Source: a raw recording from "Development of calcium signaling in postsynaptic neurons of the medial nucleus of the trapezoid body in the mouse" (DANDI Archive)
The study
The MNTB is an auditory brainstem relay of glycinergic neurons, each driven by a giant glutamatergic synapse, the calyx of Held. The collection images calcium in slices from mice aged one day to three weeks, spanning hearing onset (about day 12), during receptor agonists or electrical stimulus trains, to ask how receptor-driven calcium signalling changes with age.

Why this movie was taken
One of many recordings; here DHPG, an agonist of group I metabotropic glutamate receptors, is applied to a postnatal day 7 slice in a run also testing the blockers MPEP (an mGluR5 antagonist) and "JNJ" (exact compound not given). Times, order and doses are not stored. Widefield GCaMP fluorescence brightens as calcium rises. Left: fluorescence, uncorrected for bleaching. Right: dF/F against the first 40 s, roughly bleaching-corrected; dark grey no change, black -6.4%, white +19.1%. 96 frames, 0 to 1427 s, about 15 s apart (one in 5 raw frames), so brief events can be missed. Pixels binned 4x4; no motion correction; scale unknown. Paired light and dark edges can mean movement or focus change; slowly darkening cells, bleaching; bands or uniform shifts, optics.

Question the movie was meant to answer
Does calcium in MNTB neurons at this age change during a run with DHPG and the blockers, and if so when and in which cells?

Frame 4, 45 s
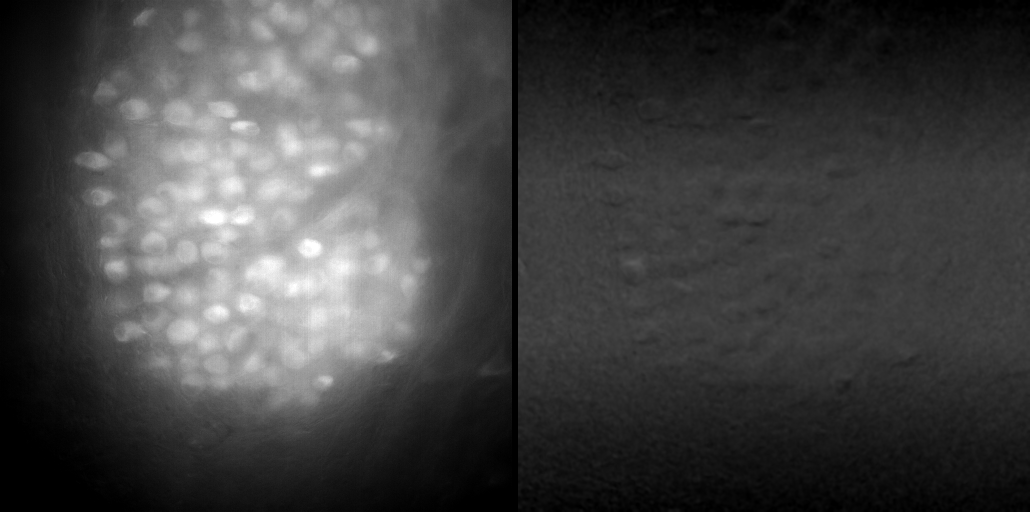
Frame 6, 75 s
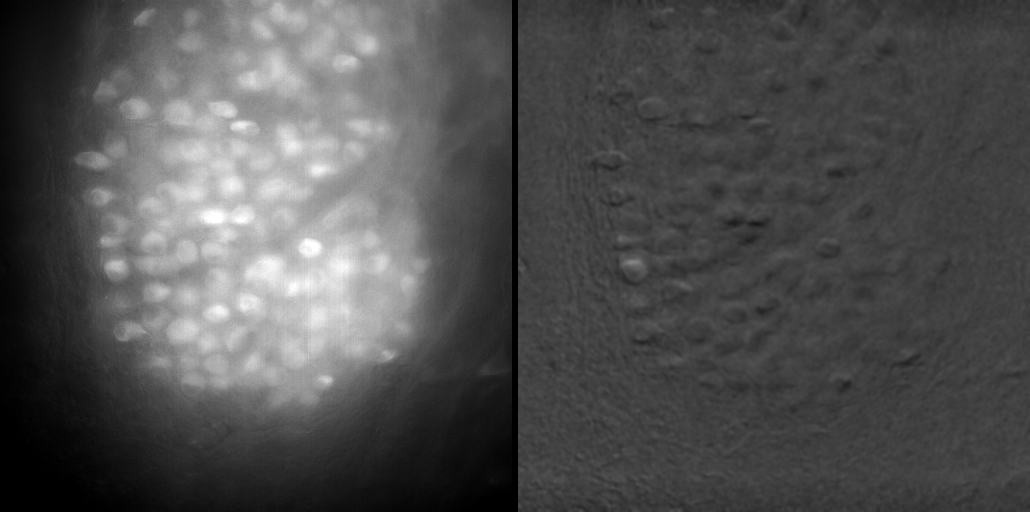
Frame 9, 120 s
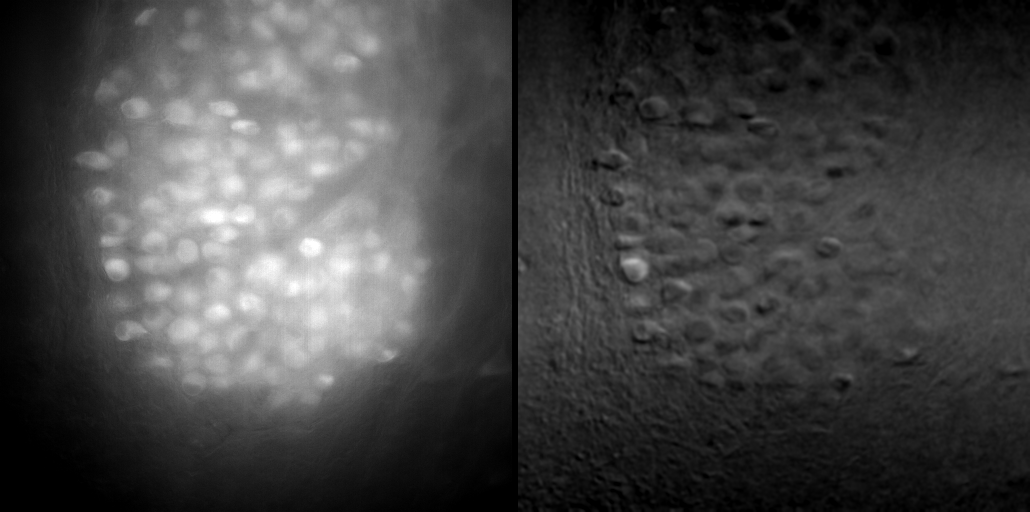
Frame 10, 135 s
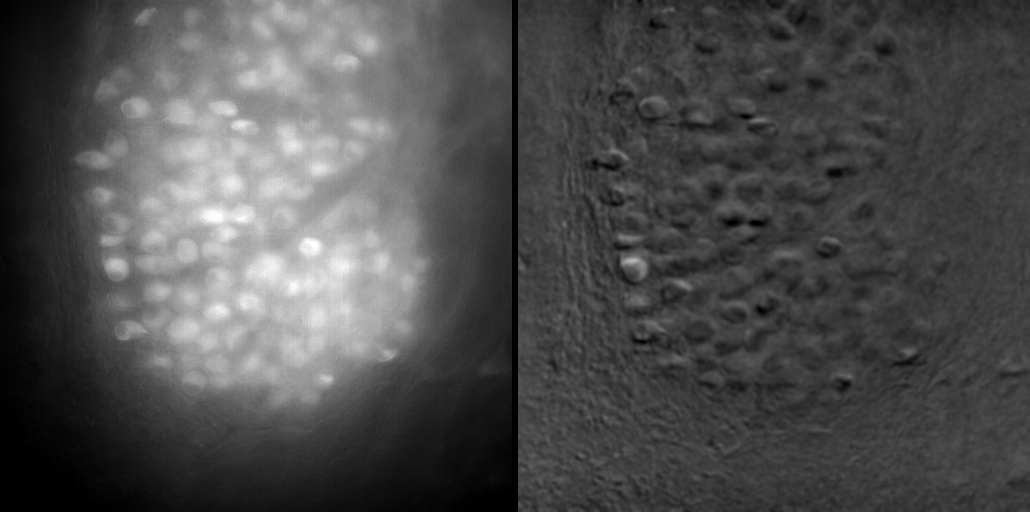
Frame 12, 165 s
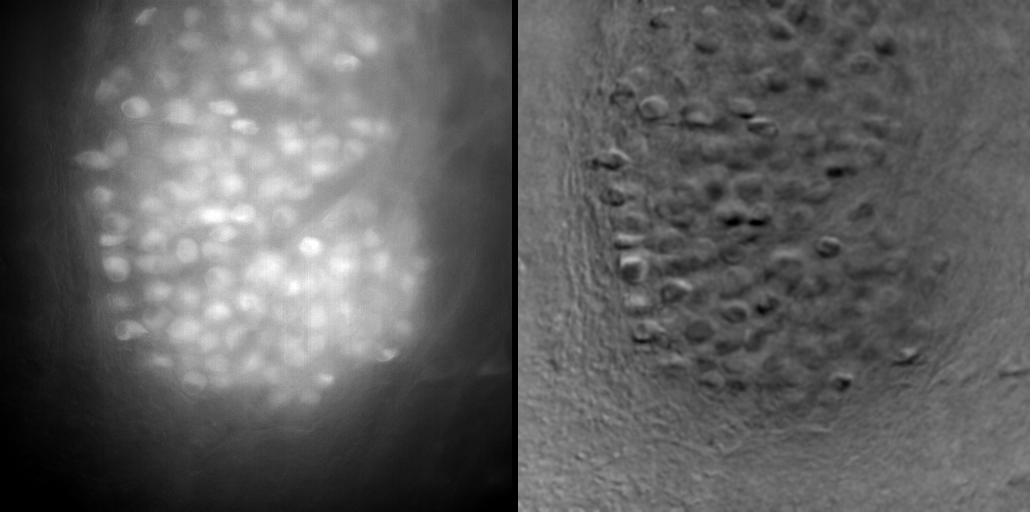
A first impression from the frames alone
Slow calcium-like rise, brief plateau, then permanent loss of signal in one neuron. The frames show this soma filling slowly from about 30 s to a plateau at 120-135 s. It dims by 165 s, is deeply dark by 195 s and dark across its whole profile by 240 s, and it never recovers. Its neighbours keep fixed edges meanwhile, so drift alone does not explain it. In other systems calcium overload can precede membrane failure, and cytosolic GCaMP can then leak out. That sequence fits here, but its cause (slice damage, light, excitotoxicity) is a guess. The rise overlaps the 40 s baseline window, so its true start may be earlier and its size slightly underestimated.

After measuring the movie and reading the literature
One neuron brightens, then quickly loses its signal
In a slice of newborn mouse brainstem, one neuron brightened for about two minutes and then lost most of its signal within about 80 seconds without recovering, most likely because it died and lost its indicator protein, but no test of cell death was made and the three other cells seen losing signal did not brighten first.

What cannot be decided comes first. This recording has no death dye, depth stack, calcium-insensitive channel, vehicle run or drug times. Whether the cell died, why, and whether DHPG, light or slicing was to blame are untested.

What is seen is clear. One of 82 detected neurons, at the edge of the nucleus, brightens against its surround from 494 raw units at 0 s to 736 at 120 s, is half lost at 180 s, nearly gone by 225 s, and does not recover in 20 minutes. It is already rising in the first frame and has a peak, not a plateau.

The loss is stronger than the rise as evidence. The slice drifts and cells pass in and out of focus throughout. No other cell among the 48-54 compared lost as much summed signal over the same interval, at any of four disk sizes, and no displaced bright body appears nearby. The rise is less secure: 0 to 2 comparison cells rise as much, depending on disk size, and the cell's edges sharpen as it brightens. My first control for focus was one cell that kept most of its summed signal while blurring; in 14 fading cells that did not hold as a rule (median 0.67, range 0.04-1.39). Refocusing may therefore contribute to the brightening.

It is not the only cell to vanish. A second soma in the same movie goes between 496 and 541 s, and a detector found one such cell in each of two of five other movies, a P8 and a P21 slice. None of these three brightened first, so the sequence of rise then loss stands at one of four events and is not a rule.

The best explanation is a neuron dying during imaging and losing its soluble GCaMP, about 70% likely. Calcium overload as the cause of the brightening is about 45%. Focus, movement in depth, or a living cell with low calcium or acid cytosol remain possible. Bleaching, lamp steps, binning and the right panel's baseline cannot make one cell vanish in the left panel.

The source paper does not discuss dying cells in the parts read and averages 8-12 selected neurons. The nearest paper opened, PMC11232372, links calcium-loaded GCaMP-filled neurons to death in acute neonatal slices, and loss of fluorescent protein is already used as a sign of neuronal death (PMC12034461). What is left as new is one cell's time course in the MNTB: an ordinary event, useful mainly as a warning when cells are chosen for averaging.

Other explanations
1. Focus change alone (about 12%; more likely as a partial cause of the rise). For: steady drift, sharpness 109 to 67 over the movie, sharpening of the target during the rise, and summed signal falling to a median 0.67 in 14 other fading cells, with a few losing nearly all. Against: those fade over minutes; the target's loss in 135 s is beyond all 48-54 comparison cells.
2. A living cell with very low calcium or acid cytosol (about 8%). GCaMP dims in both (established knowledge). Against: no recovery. The target keeps a residual haze (139, falling to 53), so not excluded.
3. The cell moves away or collapses (about 8%). Against: no displaced bright body within 50 px. A move in depth is not excluded.
4. Response to DHPG, or drug- or light-triggered damage. The target is 1 of 82 cells and is rising from frame 1; drug times are unknown and there is no vehicle run, so not testable as a trigger.
5. Bleaching or lamp steps: rejected; single-cell, fast, and the field varies by about 2-3%.

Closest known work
Nearest, opened: PMC11232372, acute neonatal P8-12 mouse neocortical slices, GCaMP6s and propidium iodide. Same: calcium-loaded, GCaMP-filled neurons spatially associated with cell death from slicing. Different: neocortex, populations by depth and incubation time; the parts read do not follow one cell from rise to loss. Left as new: only the minute-scale time course in one MNTB neuron.
PMC12034461 (opened): loss of mRuby fluorescence used as a marker of neuronal death after hypoxia-ischaemia. Different: days, calcium-insensitive protein, neocortex and hippocampus.
PMC3008710 (opened): GFP loss as astrocytes lyse after photothrombosis. Different: astrocytes, ischaemia, hours.
PMC9313431 (abstract only): delayed calcium deregulation in glutamate-treated cortical neurons; different preparation.
One search for MNTB cell death found no such report.

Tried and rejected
- Summed signal as a focus-proof measure: I first relied on one control cell, (331, 181), which kept over 80%. Widened to 14 fading cells it failed as a general rule (median 0.67, range 0.04-1.39), so I now rely on comparison with all cells.
- Displacement in the plane: no matching gain.
- Swelling: the area growth in a check came from merging with a neighbour or falling contrast; the P8 cell's edge radius stays at 8-9 px and the target's is unstable.
- Rise before loss as a rule: 1 of 4.
- Bleaching and lamp steps.
- Processing: the left panel is binned 4x4 in space and takes one in 5 raw frames, without temporal averaging stated; neither these nor the right panel's baseline can create a one-cell loss, since it is measured on the left panel. The 40 s baseline and display do affect the apparent start and size in the right panel. Sampling limits event timing to 15 s (main, P8) or 6 s (P21).
- Literature searches for abrupt GCaMP loss in single dying neurons found no closer match.

